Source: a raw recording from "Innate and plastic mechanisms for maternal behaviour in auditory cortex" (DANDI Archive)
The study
Mouse pups away from the nest emit ultrasonic distress calls, and virgin females can learn to retrieve them while co-housed with a mother and litter. The authors imaged calcium in excitatory or inhibitory neurons of female auditory cortex during pure tones, recorded pup calls and calls morphed to be faster or slower, and ask how much of the sensitivity to pup calls is innate and how experience and oxytocin shape it.

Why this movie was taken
It is one of many recordings, not chosen for what it shows, and may be uneventful. It shows the left auditory cortex, in vivo, of a co-housed virgin female (C57BL/6) by two-photon imaging. One grey panel: a calcium indicator (not named) in excitatory neurons; a cell brightens as calcium rises with firing. Pup calls with changed intervals between syllables were played; sound times are not stored, so brightening cannot be matched to a call. The clip is 232 frames, about 0.26 s apart, 0 to 59.14 s, from raw frames 318-551 of 1220. A running mean of 3 frames (0.8 s) and slight smoothing blur fast changes. Contrast is fixed, gamma 0.7. Motion and bleaching are uncorrected, so shifts of the whole picture may be movement. Scale is not recorded; the view may be rotated or mirrored.

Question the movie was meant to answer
Do excitatory neurons in the auditory cortex of a pup-experienced virgin change their calcium signal while tempo-morphed pup calls are played, and if so which cells and when?

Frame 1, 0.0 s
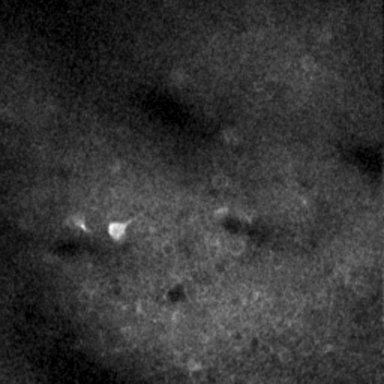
The excitatory neurons of this patch of auditory cortex sit in a mesh of their own dendrites and axons, and most are near resting calcium. In other work, such neurons receive sound-driven input from the thalamus and from cortical neighbours, while local inhibition limits how many fire. Each burst of spikes opens voltage-gated calcium channels, and the indicator reports the calcium that enters, rising quickly and decaying over a second or so. The experiment asks whether changing the gaps between pup-call syllables alters that firing in a virgin who has lived with a mother and pups.

Several somata appear as faint rings, because indicator fills the cytoplasm and is largely kept out of the nucleus; the hazy signal between them is neuropil. Dark bands and patches are probably blood vessels, which carry no indicator and shadow the tissue beneath.

One neuron stands out, its soma bright almost throughout and tapering into a dendrite; a smaller bright process lies beside a dimmer cell nearby. The bright soma could be firing now, but a filled nucleus also fits heavy indicator expression or chronically high calcium. A single frame cannot separate these; only a rise or fall over time would show activity.

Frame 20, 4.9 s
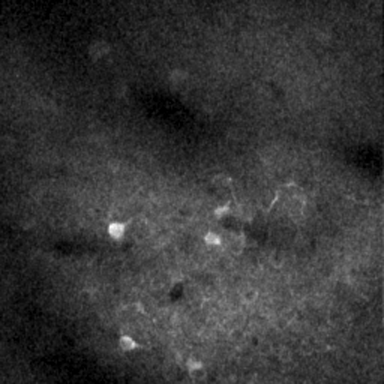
A few excitatory neurons fire in a sparse, loosely grouped episode while most neighbours stay near rest. The small process and dim cell bright at the start fade by about 1.5 s, as expected when spiking stops and pumps and exchangers clear calcium. The standout neuron also dims, then recovers by 4.1 s; its signal therefore varies with activity, although its high floor still suggests heavy expression or raised resting calcium.

From 4.1 s a soma beside the vessel brightens, and by 4.9 s it is joined by a second soma farther away and, faintly, a third. Thin, curved dendrites light up over the same period without an obvious bright parent soma. They probably belong to a neuron outside the focal plane, with calcium entering through back-propagating spikes or synaptic input. The vessels stay almost still, so sideways movement cannot explain these selective rises, though a small focus shift might contribute. Shared sound-driven input is plausible, but so is spontaneous activity.

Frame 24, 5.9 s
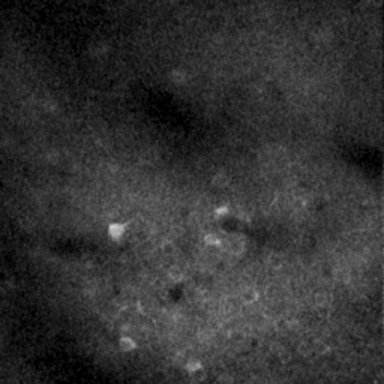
The grouped episode appears to be ending, as spiking slows and the neurons pump calcium out. The soma beside the vessel stays bright to about 5.4 s, then dims clearly by 5.9 s, while the second, more distant soma fades to a crescent with a dark nucleus. Decay over roughly a second fits clearance after a short burst. The curved dendrites disappear over the same period, whereas the small process beside the vessel and the faint third soma persist, so the neurons do not all fall together.

A change in focal depth probably accounts for part of this. The standout neuron turns from rounded to tapered and its dendrite becomes clearer as its soma dims, and several resting cells sharpen into rings; calcium alone would not reshape a soma. This strengthens the earlier focus caution, especially for the thin dendrites, which may simply have left the plane. The fading is therefore compatible with falling activity, but is not a clean measure of it.

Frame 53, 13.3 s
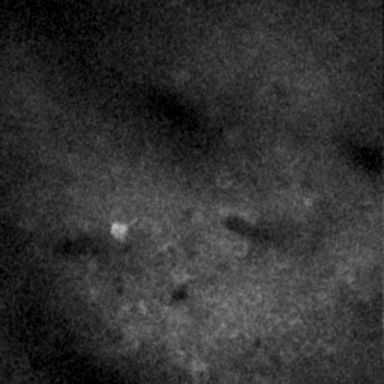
The excitatory neurons return to sparse firing, with different cells taking brief turns. The pair of bright spots beside the vessel and the more distant crescent soma have sunk toward the neuropil level by 7.2 s, completing the earlier decay. Two new cells then appear in the previously quiet region beyond the large vessel: one, far out and roughly triangular, flares at 8.4 s and is much weaker by 9.7 s, while another at the vessel's end climbs with it and stays faintly raised to about 10.8 s. At 12.0 s the crescent soma brightens again in the same place, its nucleus still dark, and has largely faded by 13.3 s.

That return is probably a second burst. Nearby processes and ring-shaped somata remain visible at 7.2 s while this cell is dark, so focus alone explains it poorly. The vessel-side cells recover only weakly at 12.0 s, so the first group does not simply repeat. Recurrence fits either repeated sound drive or spontaneous firing.

The standout neuron does not hold its level. Its soma fires weakly around 9.2 s, then clears to about half its 4.9 s signal by 11.8 s, with a small rebound at 12.8 s. Even that floor exceeds its neighbours, so a high baseline remains likely, but a lower one than its bright moments suggested.

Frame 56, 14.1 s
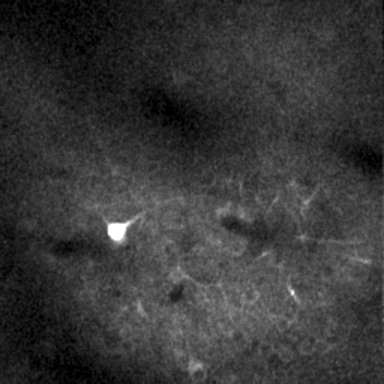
The standout neuron fires a strong burst, adding calcium to its already high baseline. Its soma climbs from 13.3 s, more than doubles, and saturates the display by 14.1 s, while the dendrite on one side brightens along its length and a second, fainter one appears opposite. Spikes back-propagating from the soma would load these proximal branches through voltage-gated calcium channels. A paler centre at 13.6 to 13.8 s suggests a nucleus that is only partly filled, which weakens the earlier idea that it is fully flooded with indicator.

Two other somata begin to rise with it, the compact soma at the lower margin and the cell beside the vessel, while resting ring-shaped somata do not brighten. A focus change would not lift only these cells, so brief shared drive is plausible.

Thin dendrites also light up across the region around the vessel, including one bright short segment first faintly seen at 13.8 s and a curved process near the small dark patch. Most lack a visible active soma, and the neuropil hardly brightens. The tissue shifts slightly and the resting rings blur as these processes sharpen, so for the dendrites a focus change probably contributes. Neither cause can be tied to a call.

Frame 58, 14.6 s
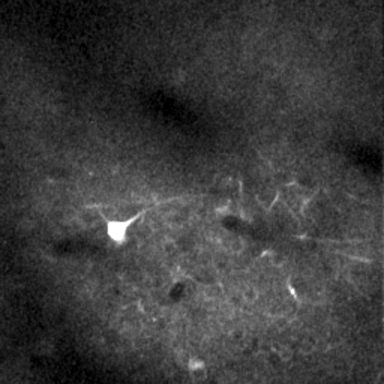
The standout neuron keeps high calcium, and more of its dendritic tree becomes visible. One dendrite now continues past a probable fork into a long, thin process arching toward the vessel, while the opposite one meets a short sideways segment; the contacts could also be crossings with other cells' processes. These distal parts were already faint at 14.1 s and strengthen by 14.6 s. Back-propagating spikes cross such distances in milliseconds, so this is not a spike seen travelling outward. Calcium could be building up during continued firing, but the saturated soma cannot show whether it is still rising.

The lower-margin soma and the vessel-side cell go on rising, to more than twice their 13.3 s signals, while resting rings stay level or blur. That supports the burst inferred at 14.1 s and makes it a loosely shared one.

The unrelated thin dendrites are less certain. The soma's lower edge and the small dark patch change shape, dendrites near the vessel sharpen, and ring-shaped somata become less distinct, so a plane shift contributes to what is visible. Axial shifts of a few micrometres alter the signal of small structures most (PMC7318612), which fits dendrites better than whole somata.

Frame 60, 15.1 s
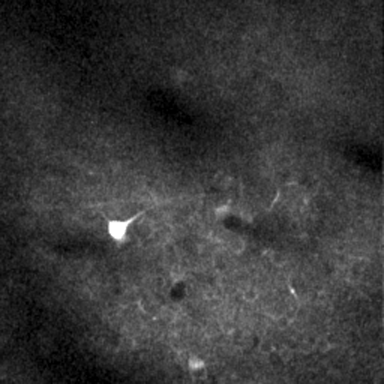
The standout neuron keeps high calcium in its soma while the visible extent of its dendritic tree shrinks. The long process arching toward the vessel is weaker by 14.8 s and nearly lost by 15.1 s, and the sideways segment near the opposite dendrite fades too. The proximal dendrite persists but looks thinner, and the soma stays saturated, hiding any modest fall in calcium.

Many unrelated dendrites around the vessel fade in the same half second, and the bright short segment loses almost half its signal. Thin dendrites can clear calcium faster than somata because they have more membrane for their volume, so part of this may be decay. A return of the focal plane also contributes: the small dark patch becomes rounder, the standout soma's base changes outline, and resting rings begin to sharpen again.

The vessel-side cell and the lower-margin soma pass their peaks at about 14.8 s and still hold nearly all of their rise. Somata that keep their calcium while the plane moves back are not explained by focus, so a shared burst that began near 14 s remains the better reading for these three cells, even though the dendrites around them cannot be counted as evidence for it.

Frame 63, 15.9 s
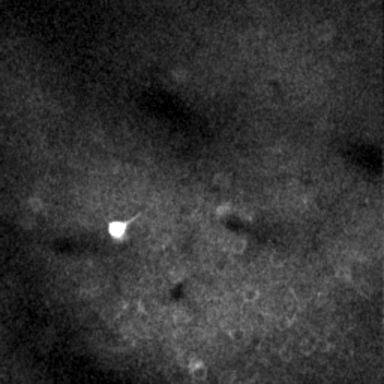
The neurons that rose together are now clearing calcium, while the focal plane moves to a level that cuts through more resting somata. The lower-margin soma loses about a third of its signal between 15.1 and 15.9 s and the vessel-side cell about a quarter, as neighbouring rings sharpen rather than dim. A focus change that brings rings out would not selectively darken these two cells, so pumps and exchangers restoring low calcium explain their fall better.

The thin dendrites beyond the vessel and the bright short segment weaken at 15.4 s and are almost gone by 15.6 s, when resting cells appear as rings with dark nuclei, clearest below the vessel and beyond the small dark patch. Falling calcium could dim the dendrites, but would not also reveal these dim somata; their appearance is better read as anatomy than as new firing.

The standout neuron's soma stays saturated but becomes rounder, and its remaining dendrite thins and shortens, as expected if the plane now cuts it differently or if calcium is leaving the thin branch first. The dark patch turns irregular again, so the plane had not settled at 15.1 s.

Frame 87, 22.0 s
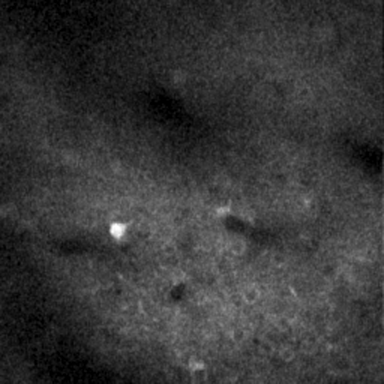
The standout neuron goes through a partial decay, a second burst and the start of another decay. Its soma dims by 17.9 s, saturates again from about 18.9 to 20.0 s, then drops out of saturation by 21.0 s and is lower still at 22.0 s. Its dendrite shortens and lengthens in step, and its opposite dendrite reappears at 18.9 to 19.5 s, as expected if back-propagating spikes load its own branches again. The plane also moves, since the soma changes outline and resting rings blur for a moment near 17 s, so part of the first dip may be focus. But between 18.4 and 19.5 s the soma gains at least a third while resting rings do not brighten, so a pause, a burst and calcium clearance fit the sequence better than a plane moving back and forth.

The vessel-side cell and the lower-margin soma behave as a pair. Both decay after 15.9 s to low levels by about 18 s, then both begin to rise at 21.5 to 22.0 s while the standout neuron is falling. Opposite changes argue against one drive shared by all three, and a common input to the pair is possible.

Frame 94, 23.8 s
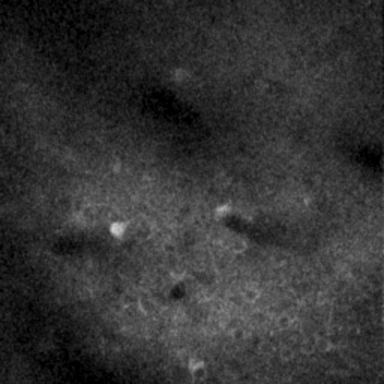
The standout neuron is probably clearing calcium after firing slows. Its soma dims steadily from 22.0 to 23.8 s with no rebound, falling by half in about 2 s, a pace that fits pumps and exchangers working against an indicator that releases calcium slowly. Its dendrite stays attached and visible throughout, and its soma keeps nearly the same width, so a real calcium fall is well supported. The lower edge slants, and a short dendritic segment beyond the small dark patch disappears, so a plane shift still contributes a little.

The vessel-side cell meanwhile fires. It climbs by about 40% to a peak at 22.5 s, and the lower-margin soma peaks almost with it at 22.8 s before falling back by 23.8 s. Their rise during the standout neuron's decay rules out uniform dimming and again separates their signal from its own. The vessel-side cell's short process then fades while its soma stays raised.

Beyond the large vessel, a faint soma rises modestly by 23.0 s and persists, possibly through weak firing or better focus. A pinpoint flash from 22.3 s is probably a one-frame detector event spread by averaging, not a synaptic signal.

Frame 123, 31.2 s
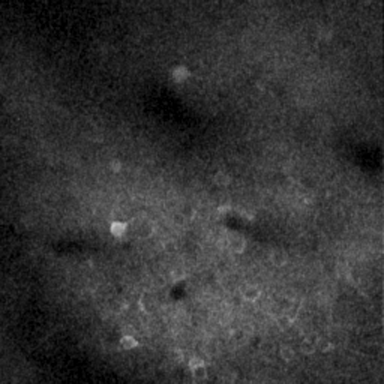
Sparse firing continues, passing from cells around the vessel to neurons elsewhere, several of which have fired before. The vessel-side cell brightens further at about 25.5 s along with its short process, while the soma just across the vessel, one of the first group, rises weakly at 25 s and is gone by 26.4 s. The vessel-side cell then fades to a faint outline by about 30 s, consistent with calcium clearance.

The soma beyond the large vessel fires a clear burst: it is faint at 28.7 s, about five times brighter by 29.7 s, and a third dimmer at 31.2 s. The crescent soma near the lower margin, seen at 4.9 and 12.0 s, fires again. It flickers up at 27.4 s, holds a weak plateau, then brightens to 31.2 s with the same tapered outline and dark nucleus. Neighbouring rings were already visible at 30.0 s, so this is a burst rather than a change of focus.

The standout neuron settles near its lowest level by 28.7 s and has risen only a little by 31.2 s. Below saturation, its rim is brighter than its centre, supporting incomplete nuclear filling. These staggered rises argue against one synchronous response, but separate sound responses and spontaneous firing both remain possible.

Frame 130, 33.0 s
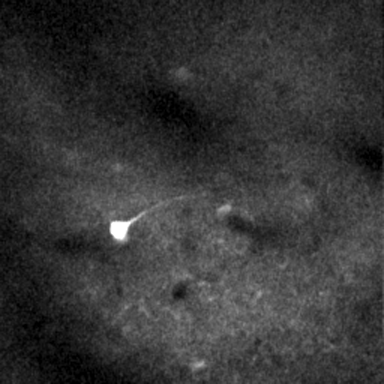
The standout neuron fires a strong burst. Its soma dims slightly until 31.7 s, doubles by 32.3 s with its rim ahead of its centre, then saturates across by 33.0 s. Its dendrite brightens with it, and the long arching branch emerges from 32.8 s along the path seen at 14.6 s, which supports that branch belonging to this cell. Spikes back-propagating from the soma would load it with calcium.

A plane shift contributes: resting cells' rings blur mostly between 31.7 and 32.3 s. The steepest rise outlasts that blur, however, and few other thin dendrites light up with it, so refocusing alone fits poorly.

The vessel-side cell brightens again at 32.8 to 33.0 s, so brief shared drive is possible this time. The crescent soma decays from 31.5 s and is nearly gone by 33.0 s. Blurring of neighbouring rings may hasten this, but the fall takes about a second to halve, as its first burst did, so it is mostly calcium clearance and its burst at 31.2 s stands.

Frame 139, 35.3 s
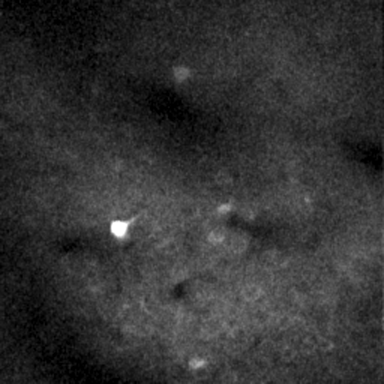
The soma just below the vessel, next to a dim ring-shaped neighbour, fires a short burst, as it did in the first group at 4.9 s. It is barely visible at 33.0 s, forms a ring around a dark nucleus by 33.8 s, stays brightest from about 34.3 to 34.8 s with extra signal on one side of its cytoplasm, then fades by 35.3 s. The adjacent ring clears slightly but never brightens comparably, so refocusing alone fits poorly, although a plane shift may hasten the apparent decay.

The compact soma at the lower margin rises alongside it, from 33.0 s to nearly twice its starting signal at 34.6 s, and the soma beyond the large vessel brightens again from 33.3 s. The vessel-side cell stays raised throughout. Several neurons therefore share this episode with the standout neuron's burst, while the crescent soma, a separate cell, stays dark. Common drive from sound or from local input is plausible.

The standout neuron's long branch extends farthest at 33.3 s, shortens by 33.8 s and is lost beyond its proximal part by 34.3 s. Thin branches can clear calcium quickly, but the small dark patch changes shape too, so focus contributes; the saturated soma hides any modest fall.

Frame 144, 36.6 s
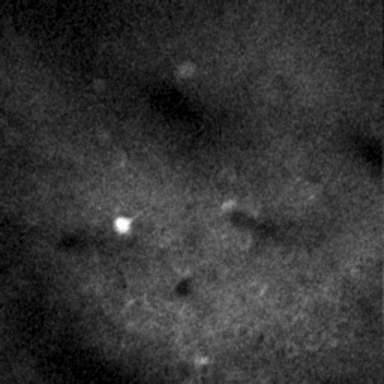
The neuron just below the vessel finishes clearing calcium from its short burst. Its soma dims stepwise from 35.3 s and is close to neuropil level by 36.1 s, while the ring-shaped neighbour beside it stays faintly visible to the end. That contrast makes real decay, over roughly a second, more likely than a focus change alone and strengthens the case for a burst at about 34.5 s.

The standout neuron probably also begins to lose calcium. Its saturated core shrinks, mostly after 36.1 s, and its dendrite thins. Its outline also softens and becomes rounder, however, so a plane shift may account for part of this.

Thin dendrites near the small dark patch sharpen at 35.6 to 35.8 s, look like a small V by 36.1 s, then weaken. With no visible active parent soma, they are probably moving through focus. The vessel-side and lower-margin somata stay raised but dim slightly, and no new soma clearly joins in.

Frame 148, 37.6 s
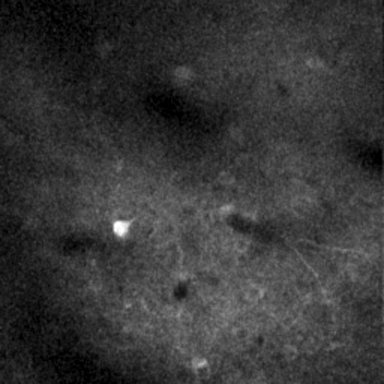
Long, thin dendrites come into view beyond the end of the vessel, either because calcium has risen in them or because the focal plane has moved to their depth. They are faint at 37.1 s, clear by 37.4 s and still present at 37.6 s, one running outward and another slanting toward the lower tissue, with no active parent soma visible. Back-propagating spikes could load both along their length almost at once. A plane shift is more likely: the whole tissue is sliding back by about a quarter of a soma's width after its largest displacement so far, and another fine process sharpens near the small dark patch.

The standout soma changes from rounded to tapered in step, and its saturated core becomes patchier. A modest calcium fall fits, but its new shape again points to focus. The lower-margin soma starts to brighten as its neighbour resolves into a ring.

Far beyond the large vessel, the triangular soma that flared at 8.4 s rises steeply from 37.1 s, and the soma at that vessel's end, which rose with it then, climbs again too. The same two cells brightening together a second time suggests shared input or a direct connection, rather than chance alone.

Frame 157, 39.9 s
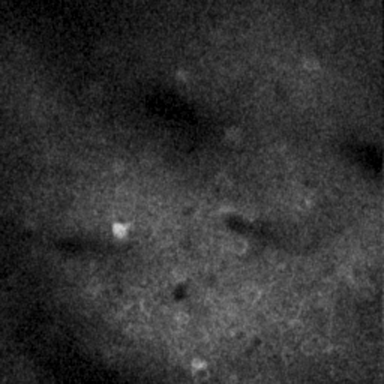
The standout neuron probably spends this interval clearing calcium after firing slows. Its soma dims progressively and leaves saturation, without a rebound, while its width stays similar, and the vessel-side cell also declines gradually. The standout soma becomes patchier and its dendrite is reduced to a short stump by 39.9 s, so a plane shift still adds to the fall.

Other neurons fire meanwhile. The lower-margin soma gains about half again to a peak at 38.4 s and has returned by 39.9 s, so it is active while the standout neuron decays. The triangular soma far beyond the large vessel peaks at 38.1 to 38.4 s and fades slowly, together with the soma at that vessel's end, repeating their joint rise at 8.4 s; this is better read as a paired burst than as a passing change in focus. Another small outlying soma rises weakly to 38.9 s and fades within a second.

The long dendrites beyond the vessel are almost gone by 37.9 s. Calcium clearance reported by a slow indicator would rarely erase them so abruptly, so they more likely left the focal plane. The ring-shaped soma below the vessel becomes clearer, and another ring emerges beside the small dark patch by 39.9 s, again better read as anatomy than firing.

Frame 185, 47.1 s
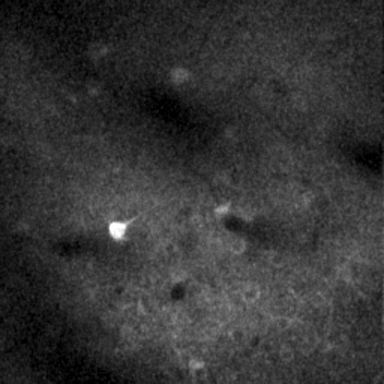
The standout neuron fires a series of bursts, and other neurons join some of them. Its soma rises to peaks at 41.5 and 43.0 s with a sharp dip at 42.2 s between them, dips again by 44.3 s, holds a raised level from 44.8 to 46.6 s, then climbs to saturation by 47.4 s with its long dendrite visible again. Repeated rises before the previous calcium has cleared would produce this staircase.

At 41.2 s the soma beyond the large vessel brightens too, and a small spot with a thin process flares between them. The same spot flared at 2.3 s. It is weaker by 42.2 s and nearly gone by 44.8 s, a decay that fits clearance after a brief burst. The vessel-side cell stays low through the first peaks, rises at 44.8 s, and is bright again at 47.1 s, when the soma beyond the large vessel also recovers. The lower-margin soma stays low, with only a small rise at 44.8 s.

Membership therefore overlaps only in part, at 41.2 and 47.1 s. Such overlap could reflect shared drive from sound or local input. The surrounding resting tissue looks no more alike at these two moments than in between, so a return to one focal depth does not explain it.

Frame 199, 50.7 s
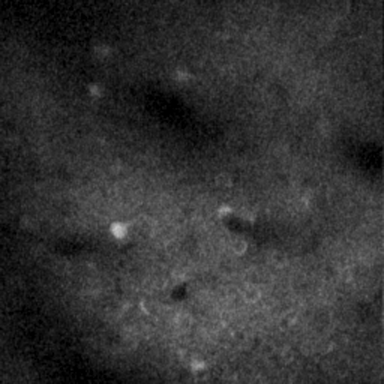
The standout neuron probably stops its burst and spends about 3 s clearing calcium. Its soma peaks near 47.6 s, leaves saturation by about 49 s and keeps dimming to 50.7 s without a rebound, while its width changes little. The long dendrite retracts from view first, largely by 48.4 s, and is then a faint stump. Thin branches can clear faster, but resting cells' rings sharpen then too, so the plane has shifted as well. By 50.7 s the soma's centre is brighter than its rim, so the earlier inference of incomplete nuclear filling no longer looks secure.

The crescent soma, seen at 4.9, 12.0 and 31.2 s, fires again at about 48.1 s. It brightens almost threefold within a second, far more than the neighbouring rings that sharpen with it, and halves over the next second. Its outline and dark nucleus are unchanged, so this is a fourth burst of one cell. Beyond the large vessel, one soma fades while another rises from 48.9 s to a peak near 50 s, which argues against uniform dimming and suggests firing in another cell.

The vessel-side cell peaks with the standout neuron at 47.6 s but loses only about a quarter by 50.7 s, so the two may share the drive and differ in how long they keep firing.

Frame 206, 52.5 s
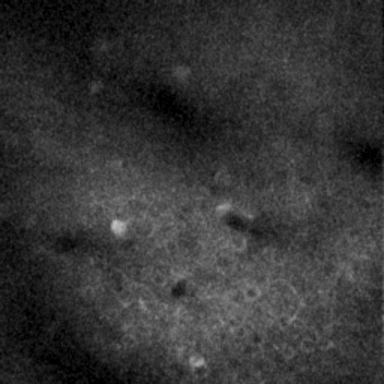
Most excitatory neurons probably stay near resting calcium while the focal plane moves into a level that cuts through many somata. From 51.7 s numerous resting cells below the vessel sharpen into rings with dark nuclei, and the lower-margin soma resolves into a partial ring. So many faint outlines clearing together, without any becoming bright, is better read as anatomy than as firing. A thin curved process, wider than any soma, also emerges among them.

The standout neuron's decline levels off: its soma stays below saturation but well above its neighbours, so calcium may be settling back to its high baseline. Its rounded outline becomes tapered and its dendrite nearly disappears, so the plane shift prevents a clean reading.

The vessel-side cell weakens by 51.7 to 52.0 s, then partly recovers as an elongated profile, probably through refocusing more than a new burst. Beyond the large vessel, the two outlying somata fade gradually, including the one thought to be firing weakly; calcium clearance and loss of focus both fit.

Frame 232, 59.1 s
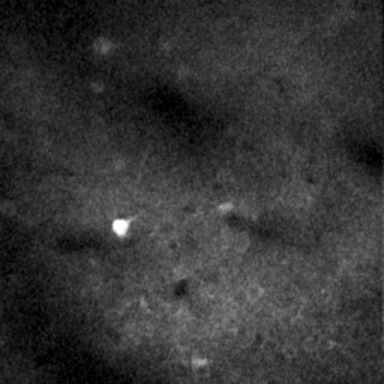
The standout neuron fires what is probably its clearest burst of the movie. Its soma keeps drifting down until 55.8 s, then more than triples within about half a second and saturates by 56.8 s as its dendrite, the long arching branch and a short opposite process light up together. Back-propagating spikes would load these branches almost at once. The largest plane disturbance of the movie comes earlier, at about 54.6 s, when resting rings blur; it leaves this soma unchanged, and the rings are sharp again before the burst, so a plane shift does not explain the jump. The arching branch is lost by 58.1 s and the proximal dendrite shortens by 59.1 s, consistent with clearance beginning in thin branches, while the saturated soma hides any modest fall.

The crescent soma fires once more, peaking at 58.1 s, and a small outlying soma rises at 57.3 s. The soma far beyond the large vessel rises with the plane disturbance at 54.8 s, but stays raised after the rings return, so weak firing is likely. The vessel-side cell shows no matching jump, only a gradual climb to 59.1 s. Individual neurons therefore change their calcium at different times, but without sound times neither a call response nor a tempo preference can be assigned.

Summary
Excitatory neurons of auditory cortex convert firing into calcium entry through voltage-gated channels, then pump the calcium out over about a second or more. Here most cells stay near rest while a small set takes repeated turns. The crescent soma toward the lower margin fires at about 4.9, 12.0, 31.2, 48.1 and 58.1 s. The soma below the vessel fires at 5.1 and 34.6 s, with weaker rises at about 12 and 25 s. Two cells beyond the large vessel rise together near 8.4 s and again near 38.4 s, and another there bursts at 29.7 s.

The standout neuron keeps a high baseline. Its strongest bursts begin at 13.6, 32.0 and 56.6 s, with further saturating rises at 18.9 and 47.4 s and declines at 22.0 to 23.8, 37.9 to 39.9 and 47.6 to 50.7 s. Many thin dendrites sharpen at 14.6 s as resting rings blur, so focus may explain much of theirs, but not the rise of the soma itself.

The crescent soma and the compact soma at the lower margin are separate cells: the first is absent at 33.0 to 37.6 s while the second persists.

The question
The movie answers partly. Some excitatory neurons do change their calcium signal during the recording. The standout neuron is low at 31.7 s, saturated by 33.0 s, low at 55.8 s and saturated again by 56.8 s. The largest plane disturbance, at 54.6 s, leaves it unchanged. A soma beyond the large vessel rises about fivefold at 28.7 to 29.7 s, and the cell below the vessel rises and decays at 33.3 to 36.1 s while its neighbour does not.

It does not show that calls caused any of this. Without sound times, a silent baseline or an inexperienced animal, neither response, tempo preference nor effect of experience can be judged. Plane shifts also reveal and hide thin dendrites, notably at 14.6 and 37.6 s.

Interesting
1. The standout neuron stays brighter than its neighbours even near its lowest. It may fire often, express much indicator or have poor calcium control. In awake rat auditory cortex, fewer than 5% of neurons fire strongly at any instant, from a skewed distribution of rates (PMC2214813), so one very active cell would not be odd. Its fluctuations are secure, the cause is not. A calcium-insensitive reference label, lower gain to avoid saturation and targeted electrical recording would separate these.

2. The same long arching branch appears with the bright soma at 14.6, 32.8 to 33.3 and 56.8 s, then fades before the soma. Back-propagating spikes with faster clearance in thin branches could explain this. Confidence is moderate, lowest at 14.6 s, when the plane was also moving. Fast imaging of several planes at once would track soma and branch without focus error.

3. Some cells keep company. The vessel-side cell and the lower-margin soma rise together near 5, 14.8, 22.6 and 34 s (correlation 0.59, and 0.71 in another recording of the same field), and the two cells beyond the large vessel form a second pair (0.72 and 0.88). The vessel-side cell joins the standout neuron at about 4.9, 14.8, 33.8 and 47.6 s but rises without it at 22.5 and 25.6 s (correlation 0.23). Shared input or similar sound preference within pairs could explain this; confidence in the pairing is moderate, because the recordings are few and depth is uncontrolled. Repeated calls with logged times, interleaved with silence, and motion-corrected traces would test whether this reflects tuning or spontaneous firing.

